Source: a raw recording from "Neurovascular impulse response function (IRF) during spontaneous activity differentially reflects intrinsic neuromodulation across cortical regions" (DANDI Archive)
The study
The authors use widefield imaging of dorsal cortex in awake, head-fixed mice to ask whether the coupling between spontaneous neuronal activity and haemodynamics depends on neuromodulation. Pupil, whisking and body movement track arousal.

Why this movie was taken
It is one of many resting-state recordings, not chosen for its content, and may be uneventful. Female Thy1-jRGECO1a mouse with a cannula; window over one hemisphere, anterior up (possibly rotated or mirrored). Left: population neuronal calcium (jRGECO1a). Middle: norepinephrine (GRAB-NE). Right: total haemoglobin (blood volume; dilating vessels brighten). All show the same field as change from each pixel's clip median, so steady differences are removed; black to white is -4.1 to +6.6% dF/F, -3.0 to +3.0% dF/F and -2.6 to +2.1 uM. Single cells are not resolved. It covers 0 to 54 s, 0.3 s per frame; in the middle and right panels every second frame is interpolated. Fluorescence was corrected for haemoglobin absorption, but vessel artefacts can remain; motion and bleaching were not corrected. No stimulus or drug. Pupil stays at 19-24% of eye diameter (recording median 23), stepping from 19 to 24 at about 22 s; small whisking and body movements recur throughout. Spatial scale not recorded.

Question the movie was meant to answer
How do spontaneous calcium, norepinephrine and blood volume vary over the cortex, and how are they related in space and time?

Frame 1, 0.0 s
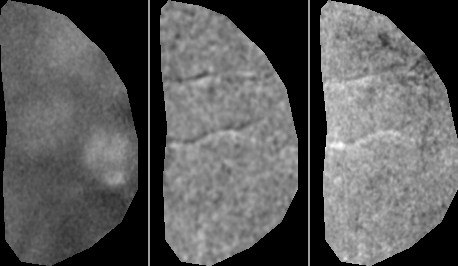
The dorsal cortex here is one hemisphere of an awake mouse, probably with the midline along the straight edge. Excitatory neurons expressing jRGECO1a report pooled spiking and synaptic activity. GRAB-NE reports norepinephrine, which locus coeruleus axons release widely as arousal changes. Haemoglobin reports blood volume. In other work, active neurons, interneurons and astrocytes relax arteriolar muscle, so blood volume rises a second or two after calcium, whereas norepinephrine can constrict vessels. The recording asks how these influences combine at rest.

At this moment activity is local: neurons in a lateral, mid-posterior patch are well above their usual level, with a small, stronger focus at its posterior edge, while neighbouring posterior cortex is quieter. Its position suggests whisker somatosensory cortex, perhaps driven by small whisking movements, though no map confirms this. Norepinephrine sits near its clip median with no matching patch; the paired dark and bright edges along its vessels probably reflect slight brain movement or imperfect haemoglobin correction rather than release. Blood volume is modestly raised over much of the hemisphere, lower anterolaterally, and also lacks a matching hotspot. The vessels may not yet have responded to this activity, or its local effect may be too weak to see; one frame cannot tell.

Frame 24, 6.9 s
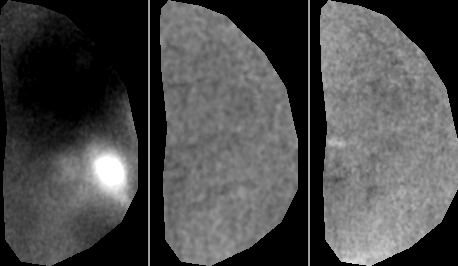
Excitatory neurons in the lateral, mid-posterior patch are now firing in a strong, compact burst, while much of anterior cortex has fallen well below its usual activity. The first note's weak patch faded and flickered back at 4.8 s, and most medial cortex fell silent at 3.0 s. By 6.6 s the patch itself was below its median; its calcium then rose by more than 7% within 0.3 s, so its neurons were recruited almost together. Sensory input, perhaps from whisking, could drive this burst. The anterior drop may reflect lost excitatory drive or recruited inhibition; blood volume there is near its median, so haemoglobin absorption is an unlikely cause.

Blood volume surged across the hemisphere at 2.4 s and reversed by 3.6 s, then swung up again at 4.2 s, far more widely than any calcium patch. Such brief swings may involve body movement or pressure. Vessels darkened sharply in the GRAB-NE signal during the surge, probably from uncorrected absorption. GRAB-NE is measured only every 0.6 s and was slightly low at its last sample, so no visible release preceded the burst; release during the burst cannot be judged. Blood volume has not yet risen locally.

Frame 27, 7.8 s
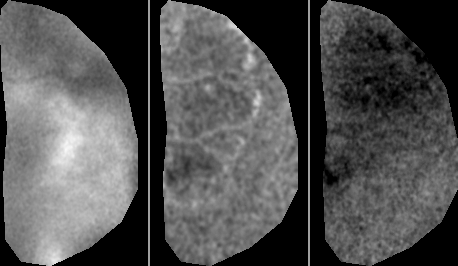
Excitatory activity is now sweeping out of the lateral burst as a wave: neurons medial to it join by 7.2 s, more posterior and lateral cortex by 7.5 s, and a band reaching anteromedially by 7.8 s. The starting site has meanwhile dropped into its surroundings, so its burst was brief. Corticocortical axons could relay such a spread, though thalamic or movement-related input reaching areas in sequence would look similar. The anterior suppression lifted mostly within 0.3 s, so it was a transient trough; the most anterior cortex still joins only weakly.

Blood volume is falling, most strongly anteriorly, where calcium had just dipped, and less posteriorly. This may be a delayed vascular response to that quiet spell, but the earlier brief swing means a pressure or movement effect remains possible. Vessels brighten in GRAB-NE as haemoglobin falls, the reverse of the earlier surge, which supports residual absorption; the tissue between them shows no broad norepinephrine rise accompanying the wave.

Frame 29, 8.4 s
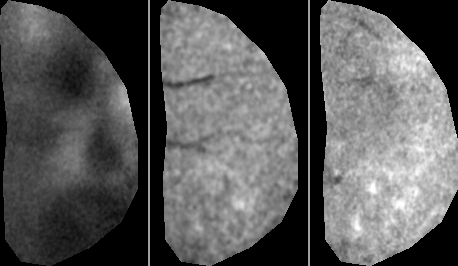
The widespread excitatory wave has ended, leaving a trough with brief, local bursts. Calcium falls across most of mid and posterior cortex within 0.3 s and drops below its median. jRGECO1a itself takes a few hundred milliseconds to decay, so these areas probably stopped firing almost together, perhaps through inhibition and adaptation. Anterolateral neurons, which had barely joined the wave, burst strongly at 8.1 s and are replaced by a deep trough around the same site at 8.4 s. Activity at the lateral edge appears farther anterior, by spread or separate recruitment. The medial strip outlasts its neighbours but is only near its median.

Blood volume rebounds across the hemisphere, most posterolaterally. It could be a response to the posterior burst and wave, but its breadth and speed resemble the earlier swing, so pressure or movement may contribute. GRAB-NE vessels darken again, and a posterior GRAB-NE spot matches a haemoglobin spot; both suggest imperfect correction, so the slight tissue brightening is weak evidence for norepinephrine release.

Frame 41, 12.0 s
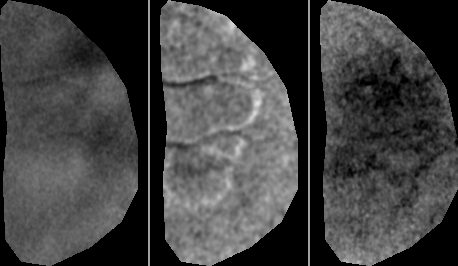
Blood volume is now collapsing across the hemisphere after staying high until about 10.2 s. That plateau lasted longer than the earlier brief swing, which makes a vascular response to the burst and wave more plausible. The fall, about 1.6 uM between 10.8 and 12.0 s, is deepest in mid and anterolateral cortex but reaches every region together, so a pressure or movement swing probably contributes alongside any vessel narrowing.

Excitatory neurons had been deeply quiet anterolaterally at 9.0 s. Activity then rose broadly by 10.2 s, with a strong posterolateral burst. At 11.1 s the lateral, mid-posterior site of the 6.9 s burst fired again, compactly and almost as strongly, while anterior cortex was silent, and a broad trough deepest anterolaterally followed at 11.4 s. Posterior cortex now keeps more blood volume, consistent with a delayed response to the posterolateral burst. The second trough coincides with the fall, so it is probably too late to have started it.

GRAB-NE shows no broad rise before the fall, only a transient dip at 9.0 s, so norepinephrine-driven constriction is not supported. Its bright lateral vessels probably reflect residual absorption; their dark medial stretches suggest movement too.

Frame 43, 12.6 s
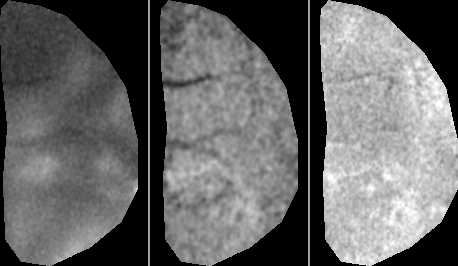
Blood volume rebounds across the whole hemisphere within 0.6 s, from well below to above its median, highest along the lateral edge and posteriorly. Arteriolar muscle rarely relaxes this fast everywhere at once, so the fall and rebound probably reflect movement or a pressure change more than local dilation.

Excitatory neurons are meanwhile reorganising locally. A compact medial, mid-posterior focus appears by 12.3 s, and by 12.6 s smaller patches join it just anterior along the medial edge and laterally, while the posterolateral margin becomes more active. The anterolateral trough fills in as anteromedial cortex goes quiet. These bursts are too recent and too local to have caused the blood-volume rise.

The bright lateral vessel outlines in GRAB-NE vanish as haemoglobin recovers, again supporting residual absorption. The dark medial vessel persists despite the rebound, which fits brain displacement better. Tissue norepinephrine shows no broad rise.

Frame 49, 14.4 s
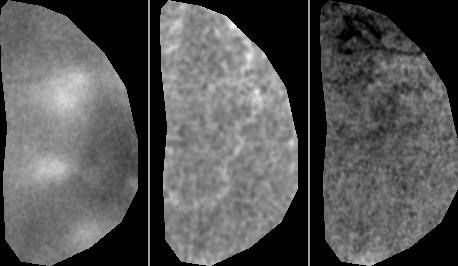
Excitatory activity is passing from lateral cortex toward the midline. The patches of 12.6 s die away by 12.9 s. Lateral-edge neurons then fire by 13.5 s and, at 13.8 s, form a strong patch beside an anterolateral trough. By 14.1 s the active patch lies more medially and anteriorly, and the lateral cortex falls quiet. Corticocortical axons linking sensory and motor areas could relay this, though sequential input is possible. The medial, mid-posterior focus also fires again near its 12.3 s site, suggesting a locally connected population that is repeatedly recruited.

Blood volume falls from anterior to posterior: slightly by 13.2 s, steeply along branching anterior vessels by 13.8 s, and across the hemisphere by 14.4 s. This graded fall follows anterior neuronal quiet by about one to two seconds, so narrowing vessels are plausible, although pressure changes could contribute. The new bursts have no local blood-volume rise yet.

Tissue GRAB-NE dips briefly at 13.2 s without a preceding rise. Its looping vessel outlines stay bright while haemoglobin is low, as residual absorption predicts; only the transverse vessels' sharp lines of 13.8 s fade by 14.4 s, which fits brain displacement.

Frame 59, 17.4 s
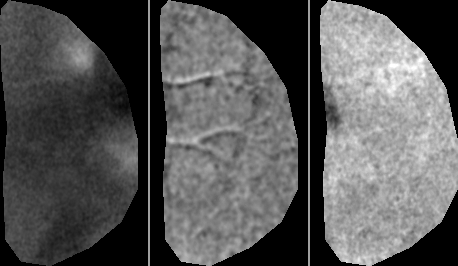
Excitatory activity links up, bursts, spreads widely and then shuts down across most of the hemisphere. The two medial patches of 14.4 s join into one curved band by 15.0 s, as if the neurons between them were recruited through local or corticocortical connections. By 15.3 s the band is gone, and lateral, mid-posterior neurons near the 6.9 s site fire an intense, compact burst. By 16.2 s activity is moderate over nearly the whole hemisphere, strongest laterally and centrally, before calcium sinks broadly by 17.4 s, sparing anterolateral and lateral foci. Blood volume was also high at 15.0 s without such silence, so absorption alone is an unlikely cause; inhibition or lost drive is plausible.

Blood volume rebounds within 0.6 s by 15.0 s, falls to one of its lowest levels at 16.2 s just as activity is widespread, then rises again. Its whole-hemisphere swing is therefore not following activity at that moment. A medial-edge deficit persists through the last rise, so it is local: perhaps constriction, a midline vein or displacement.

Tissue GRAB-NE dips at 15.0 s and peaks briefly at 16.2 s, opposite to haemoglobin, so residual absorption can explain both. Medial vessels switch from dark to bright with shadowed edges by 17.4 s, suggesting brain movement.

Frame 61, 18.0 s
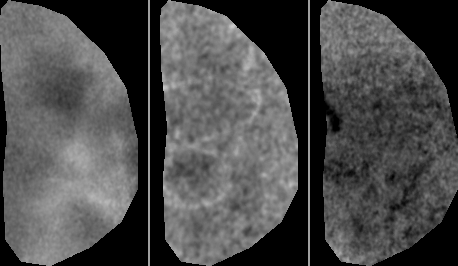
Excitatory neurons break the broad silence with a burst at the lateral focus that was already active at 17.4 s. By 17.7 s it is strong and extends medially, while mid and posterior cortex recover and the anterolateral focus fades. By 18.0 s the lateral site has quieted, leaving a weaker patch medially and a posterolateral streak. This resembles the earlier lateral-to-medial sequences, so a repeatedly used corticocortical route is plausible, though sequential input is possible. Anterior cortex recovers around a remaining trough.

Blood volume falls steeply within 0.6 s, most across mid cortex and less anteriorly. Vessels may be responding to the preceding silence, but the speed again favours pressure or movement. Residual absorption could exaggerate the widespread calcium recovery, but not the travelling burst. The medial-edge deficit deepens, confirming a persistent local effect.

Tissue GRAB-NE shows no clear broad rise. A medial, mid-posterior patch inside a vessel loop darkens over low haemoglobin, opposite to the vessels around it. It did the same at 7.8 and 12.0 s, each time haemoglobin was low, so overcorrection of that tissue is likelier than a local norepinephrine dip.

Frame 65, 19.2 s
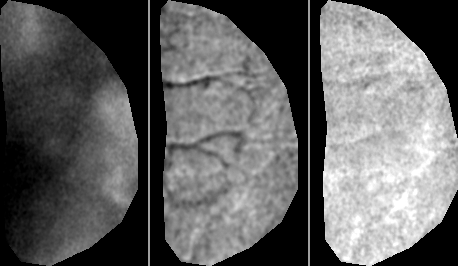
Excitatory activity peaks laterally and then gives way to a broad silence that is deepest medially. By 18.3 s lateral neurons and a posterolateral band fire strongly while anterolateral cortex falls into a deep trough. Within another 0.3 s most of the hemisphere drops below its median. Inhibition or lost shared drive is plausible, since calcium falls while haemoglobin is still low, before absorption could mimic it. By 19.2 s medial, mid-posterior cortex is quietest, while two lateral-edge foci and an anteromedial patch become active.

Blood volume begins recovering by 18.6 s and is high everywhere by 19.2 s, most along a branching posterolateral vessel. This follows the nearby calcium band by about a second, fitting vasodilation, but the same vessel was most depleted at 18.0 s, so a pressure swing could also explain it. The medial-edge deficit disappears, so it was reversible rather than lasting.

Medial vessels darken in GRAB-NE as haemoglobin rises, suggesting residual absorption. The dark medial patch clears, but tissue shows no broad norepinephrine rise.

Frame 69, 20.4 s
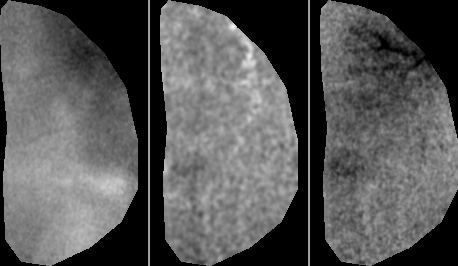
Excitatory activity again travels from lateral cortex toward the midline, then restarts posterolaterally. Lateral neurons form a broad patch by 19.5 s while medial cortex stays quiet. By 19.8 s activity has moved medially into a central focus, supporting a repeatedly used corticocortical route, though sequential input still fits. The lateral source then falls into a deep trough, continuous with the anterolateral one, perhaps through inhibition or adaptation. A separate, compact posterolateral burst appears at 20.1 s and extends medially by 20.4 s, as mid and posterior cortex become active.

Blood volume drains over about a second, most along a branching anterolateral vessel and in a medial, mid-posterior patch. Neurons were silent near these sites at 18.3 and 19.2 s, so delayed vessel narrowing is more plausible here than in the uniform swings. The medial deficit recurs, however, so displacement remains possible.

GRAB-NE falls slightly in that medial patch, as at 18.0 s. The patch has darkened each time haemoglobin was low, so it probably reflects overcorrection and says little about norepinephrine or constriction. Its bright lateral vessels only partly match the haemoglobin-poor ones, and tissue shows no sustained rise.

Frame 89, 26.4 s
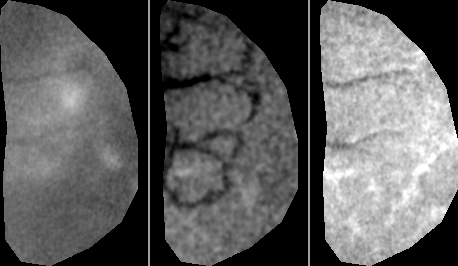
Excitatory cortex passes through its largest activation so far and back to quiet. Anterolateral neurons fire at 21.3 s where the deep trough had been, lateral and central neurons join by 21.6 s, and the posterior margin bursts at 21.9-22.2 s. By 22.8 s almost the whole hemisphere is active, most strongly in central and anteromedial cortex, with mean calcium 4.3% above its median. The pupil steps up and whisking is the strongest yet, so arousal or movement-related drive is plausible. Activity is gone by about 24 s, apart from a lateral burst at 24.9 s; now a central-anterior and a lateral focus are active.

Posterior and medial blood volume rises relative to the rest by 23.4 s, about a second after the posterior burst, which fits local vasodilation. The hemisphere as a whole gains almost nothing, however: it is only 0.2 uM above its median at 23.4 s, falls to -1.5 uM by 25.2 s, then surges to +0.9 uM from widespread quiet. Global blood volume therefore does not simply follow global activity.

Tissue GRAB-NE peaks at 24.0 s with haemoglobin at its median, falls back by 24.6 s and peaks again at 25.8 s. Release that opposes dilation is possible, but similar single-sample peaks occurred at 16.2 and 21.6 s. Bright vessels turning dark as haemoglobin surges favour residual absorption, and transverse vessels dark in all three signals suggest displacement.

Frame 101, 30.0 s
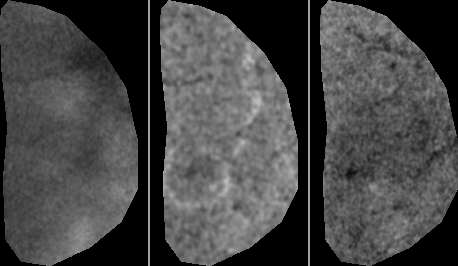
Excitatory activity now moves backward along the lateral cortex, a different route from the earlier lateral-to-medial sequences. Anterolateral neurons fire at 27.0 s, a broad lateral band follows at 27.6 s, separate lateral, mid-posterior and central-anterior foci stand out at 27.9 s, and a strong posterolateral burst extends medially at 28.2 s. Corticocortical relay or sequential sensory input could produce this order. Anterolateral and lateral cortex then fall into a deep trough by 28.8 s, probably through inhibition or adaptation. Anterior cortex recovers only briefly, leaving weak posterior activity by 30.0 s.

Blood volume drops steeply by 27.6 s, then recovers first anterolaterally at 28.2 s, about a second after neurons fired there. This fits local vasodilation better than a uniform pressure swing, but the broad rise at 28.8 s and fall by 30.0 s remain ambiguous.

GRAB-NE vessels again change opposite to haemoglobin, and tissue shows no sustained norepinephrine rise. The transverse vessels gain paired bright and dark edges at 29.4 s in both signals, strengthening the displacement reading. The medial dark GRAB-NE patch recurs over low haemoglobin, as it has each time, which fits overcorrection of that tissue.

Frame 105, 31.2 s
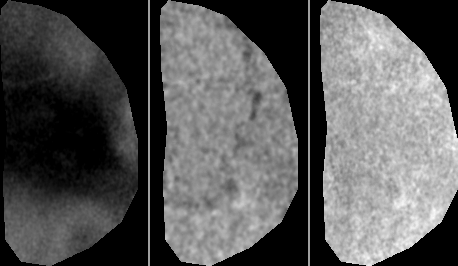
Excitatory neurons shut down across mid cortex, from the midline almost to the lateral edge, after a brief run of local bursts. Anterolateral neurons recover from a trough and, with a compact medial, mid-posterior focus, become active by 30.6 s. That medial focus fades at 30.9 s as a lateral trough opens and posterolateral streaks fire. By 31.2 s calcium in mid cortex is about 4% below its median, while posterior, anterolateral and lateral-edge neurons are spared. Regional inhibition or lost thalamic or cortical drive is plausible; uniform haemoglobin absorption cannot produce this shape.

Blood volume rises everywhere by 30.6 s and then holds, before the deep silence. The posterolateral burst at 28.2 s could contribute, but the breadth and speed favour pressure or movement. Vessels may simply not have had time to respond to the silence.

Tissue GRAB-NE dips at 30.6 s and recovers, without a clear sustained rise. The transverse vessels darken, then largely vanish while haemoglobin stays high, so absorption alone cannot explain them. A bright posterior spot matches a haemoglobin spot, making local norepinephrine release doubtful.

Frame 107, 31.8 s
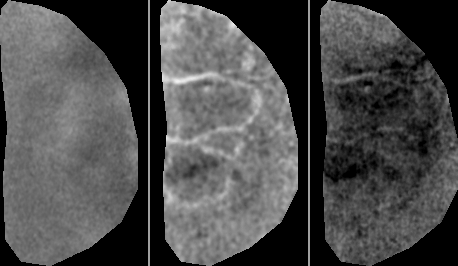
Excitatory neurons restart across mid cortex within 0.3 s of the deep silence, with a lateral, mid-posterior burst and a weaker oblique band reaching centrally. By 31.8 s both have faded, leaving a weak central patch in nearly even, near-median activity. This again fits a lateral-to-medial relay, though a shared thalamic input ending the silence could also explain the near-simultaneous recovery.

Blood volume drops within 0.6 s, most across mid cortex, while the anterior tip and posterolateral margin keep more. That shape roughly matches the silence at 31.2 s, so vessels there may be narrowing as neuronal drive is lost. The delay is short for arteriolar muscle, however, so a pressure or movement swing probably contributes.

Looping vessels brighten sharply in GRAB-NE as haemoglobin falls, supporting residual absorption, but the transverse vessels are bright in both signals, which fits displacement better. The medial GRAB-NE deficit recurs over low haemoglobin. Tissue shows no broad norepinephrine rise that could explain constriction.

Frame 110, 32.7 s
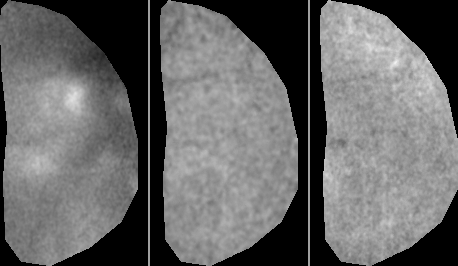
Excitatory neurons are firing in alternating local bursts around a brief, broad lull. The weak central patch becomes a compact burst with a posteromedial tail at 32.1 s, while lateral, mid-posterior cortex falls quiet. By 32.4 s most of the hemisphere is below its median, with only a weak medial, mid-posterior patch standing out. That patch strengthens by 32.7 s, near the site recruited at 12.3, 14.4 and 30.6 s, as a second focus fires just anterolateral to the central burst. Recurrent local connections could favour these sites, with inhibition or adaptation producing the lull. Calcium recovers while haemoglobin keeps rising, so absorption alone cannot explain the sequence.

Blood volume rebounds across the hemisphere within about a second, too fast and too broadly for arteriolar muscle alone, so pressure or movement probably contributes. It recovers furthest at the anterior end and anterolaterally, although neurons there have been no more than weakly active for over a second. Anterolateral cortex also gained most in several earlier upswings, so this excess need not be a local response.

GRAB-NE vessels and the medial deficit fade as haemoglobin recovers. The anterior transverse vessel turns faintly dark in both signals, fitting displacement. Tissue shows no broad norepinephrine rise.

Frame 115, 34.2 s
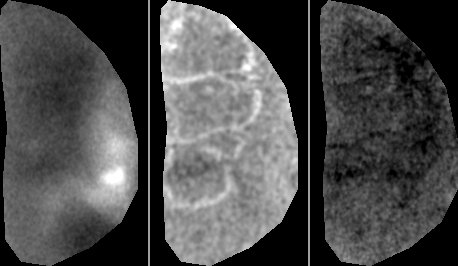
Excitatory activity shifts from central cortex to the lateral, mid-posterior site of the 6.9 s burst, through a brief broad quiet. The anterolateral part of the central burst peaks at 33.0 s and fades by 33.3 s. Lateral, mid-posterior cortex is in a trough at 33.6 s but fires compactly by 33.9 s, then activity spreads forward along the lateral edge and posteromedially by 34.2 s, leaving a posterolateral trough. Rebound from inhibition or fresh sensory input could trigger it.

Blood volume peaks at 33.0 s and drains over about a second, most along branching anterolateral vessels, where nearby neurons were quiet at 32.4–32.7 s. Delayed narrowing is possible, but the neighbouring central burst brings no local rise, and pressure may contribute.

GRAB-NE vessels are darkest at 33.6 s, after the haemoglobin peak, and edged, so displacement probably adds to absorption. Tissue GRAB-NE dips then, and brightens only after blood volume starts falling, so norepinephrine is unlikely to have initiated that fall.

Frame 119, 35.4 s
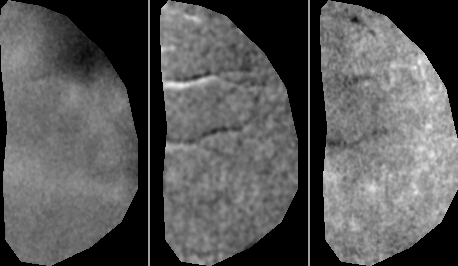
Lateral excitatory neurons fire twice, then fall back into near-even activity. The 34.2 s burst strengthens by 34.5 s and sends a band anteromedially, but has nearly collapsed by 34.8 s, with only a weak posterior band. By 35.1 s the lateral, mid-posterior site fires again alongside a patch farther forward, while medial cortex is quiet. Both are gone by 35.4 s, as anterolateral cortex sinks into a deep trough. Recurrent excitation cut short by inhibition or adaptation is plausible, as is repeated sensory input.

Blood volume stays low until 34.8 s, then rebounds within 0.6 s, most laterally and posteriorly and least anteromedially. The lateral excess follows the 34.5 s burst by about a second, fitting vasodilation, but the rise also covers the formerly quiet posterolateral cortex, so pressure or movement probably contributes.

Tissue GRAB-NE falls and its looping vessels vanish as haemoglobin rises. Waning norepinephrine constriction is possible, but residual absorption explains both; the transverse vessels' newly paired edges again suggest displacement.

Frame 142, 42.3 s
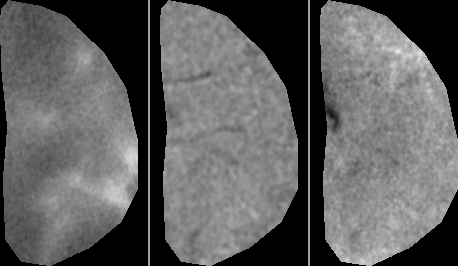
Excitatory neurons go from broad activation through a run of local bursts, a deep silence and a restart. By 36.6 s the anterolateral trough has filled in and most of the hemisphere is active, strongest medially. Medial, mid-posterior and posterior-margin foci follow at 37.8 s, and a compact posterolateral burst at 39.9 s. At 40.8 s about three quarters of the cortex is more than 1.5% below its median, the most widespread silence so far. The lateral edge breaks it at 41.1 s, the lateral, mid-posterior site fires a compact, intense burst at 41.7 s, and activity now reaches medially in an oblique band, with a new anterolateral focus. Shared loss of drive, then corticocortical relay or sequential input, would fit.

Blood volume is low anterolaterally at 36.6 s, about a second after neurons there fell silent, consistent with local narrowing. It then swings widely, high at 37.8 s, very low at 39.0 s, above its median at 40.2 s and very low again at 41.4 s, which favours pressure or movement. A curved medial-edge deficit outlasts the rebounds: venous emptying or displacement.

Tissue GRAB-NE rises at 39.0-39.6 s while haemoglobin is low, but is back at its median by 40.2 s and then flickers. Residual absorption or a brief release could explain it; sustained norepinephrine-driven constriction is not supported.

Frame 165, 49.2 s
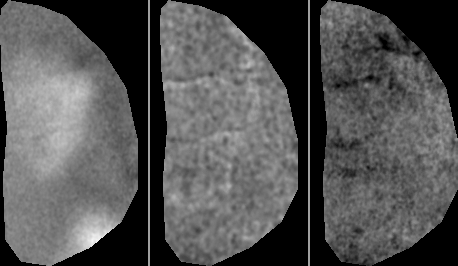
Excitatory neurons alternate between focal bursts, one broad activation and a prolonged silence. Anterolateral and lateral, mid-posterior foci fire at 42.9 s and the central and medial cortex at 43.2 s. The posterior margin then bursts strongly at 43.8 s. By 45.0 s two thirds of the cortex is active, most strongly anteromedially, but posterior cortex is silent by 46.2 s, leaving an arc along the lateral edge at 46.8 s. Nearly everything is quiet from 47.4 to 48.0 s except an anterolateral focus. The lateral, mid-posterior site restarts activity with a compact burst at 48.6 s, and now a broad central-to-anteromedial area and a posterolateral-margin site are active. Renewed thalamic or cortical drive after shared inhibition is plausible.

Blood volume rises locally at the posterior margin, peaking about 1.2 s after its 43.8 s burst, as expected of neurovascular coupling. The hemisphere as a whole falls after the 45.0 s activation, reaching about -1 uM at 46.8 s, swings to +1.1 uM at 48.0 s in the middle of the silence and is low again now, so those swings favour pressure or movement.

Tissue GRAB-NE dips as haemoglobin rises at 45.6 and 48.0 s and stays slightly low from 46.8 to 49.2 s, without a sustained rise.

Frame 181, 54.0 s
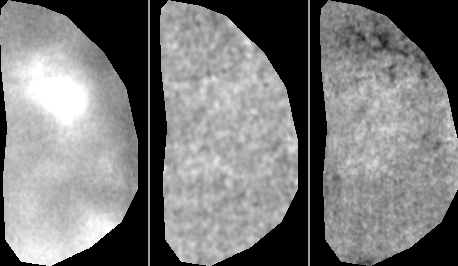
Excitatory cortex fires strongly, quietens to near its median, then builds into a second near-total activation. The central activity of 49.2 s peaks at 49.5 s just medial to its earlier centre and gives way to two compact mid-posterior foci by 50.7 s. From 51.6 to 53.1 s calcium hovers around its median, dipping modestly at 52.5 s, with weak foci remaining; this is a lull rather than a deep silence. Activity regrows from 53.4 s, and by 54.0 s nine tenths of the cortex is more than 2% above its median, with an intense anteromedial burst and a posterior-margin focus. Growth over about 0.6 s suggests progressive recruitment, through local connections or rising thalamic or movement-related drive.

Blood volume in central and medial cortex is about 0.9 uM above the hemisphere average 0.9-1.5 s after the 49.5 s burst, while posterolateral cortex, which had gone quiet, is low by 51.6 s; both fit local coupling. The broad rise at 52.8 s follows only a lull, so it need not be neuronal. The final burst is too recent to explain the anterior deficit now.

Tissue GRAB-NE peaks at 51.0 s, falls back, then climbs steadily from 51.6 s to about +1% now while haemoglobin is low and then raised, so absorption is not a simple explanation. Norepinephrine release alongside the growing activity is possible, without clear constriction.

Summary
Excitatory neurons, reported by jRGECO1a, recruit one another through local and corticocortical connections, with thalamic input, while inhibition probably limits their bursts. In other work, active cells dilate arterioles within about a second or two and norepinephrine can constrict them.

Here calcium alternated between compact bursts, spreading activity and broad quiet. A lateral burst at 6.9 s became a wave by 7.8 s. Activity repeatedly moved from lateral cortex toward the midline (13.8–14.1, 17.7–18.0 and 19.5–19.8 s); over the whole clip lateral cortex tended to lead central cortex by about 0.3 s. The largest activation, at 22.8 s, reached nearly the whole hemisphere as the pupil stepped up and whisking was highest, and another was building at 54.0 s. The most widespread silences came at 31.2, 40.8 and 47.7 s.

Blood volume swung mostly as a whole, often reversing within 0.6 s, with regional differences superimposed. GRAB-NE showed no large sustained change. Pupil size stayed in a narrow range, but mean calcium in 2 s bins rose with whisking (correlation 0.63) and body movement (0.56).

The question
Partly. Locally, yes: after the hemisphere average is removed, blood volume follows calcium in the same place by 0.6–1.2 s (mean correlation 0.38, against 0.10 for time-shifted data), in both halves of the clip and nearly all regions. This fits neurovascular coupling. Globally, no: mean calcium predicts mean blood volume no better than chance, and most blood-volume variance is global.

Norepinephrine cannot be resolved here. GRAB-NE varied no more (SD 0.51%) than the norepinephrine-insensitive sensor in another mouse (0.59%). Its vessel pattern followed total haemoglobin (correlation 0.87), and its medial dark patch did too (0.90), so both are mainly correction errors; paired vessel edges are displacement. A weak association with pupil size (0.44) and slight rises near 24 s and at 51.6–54.0 s are only suggestive. This clip cannot show whether norepinephrine alters the coupling.

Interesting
First, the 22.8 s activation raised mean calcium by 4.3% yet brought at most 0.2 uM of extra mean blood volume before a fall to -1.5 uM. A global swing may have masked dilation, or constriction opposed it (low confidence; one event). In other work, global haemodynamic fluctuations are separable from local ones and track pupil size (PMC4922613). Test many such events with a reliable norepinephrine readout.

Second, bursts returned to the same few sites: a compact lateral, mid-posterior site fired intensely at 6.9, 11.1, 15.3, 34.2, 41.7 and 48.6 s, and the posterolateral margin at 10.2, 21.9, 43.8 and 49.2 s. Shared sensory drive or strong local connections could explain this (moderate confidence). Map the areas and align bursts to whisker and limb video. Anterolateral troughs during lateral bursts looked striking, but the two areas were positively correlated overall, so a general inhibitory link is not supported.

Third, 89% of the variation in hemisphere-wide blood volume was faster than 0.2 Hz. Another resting clip of this mouse was similar (83%), but a clip under noradrenergic blockade, with the animal almost still, had 2%. Steady camera noise is therefore unlikely; breathing, pressure, movement or aliasing remain possible, and drug and stillness are confounded. The swings did not track body movement in 2 s bins. Record respiration, heartbeat and motion at higher frame rates, in still and moving periods with and without blockade.

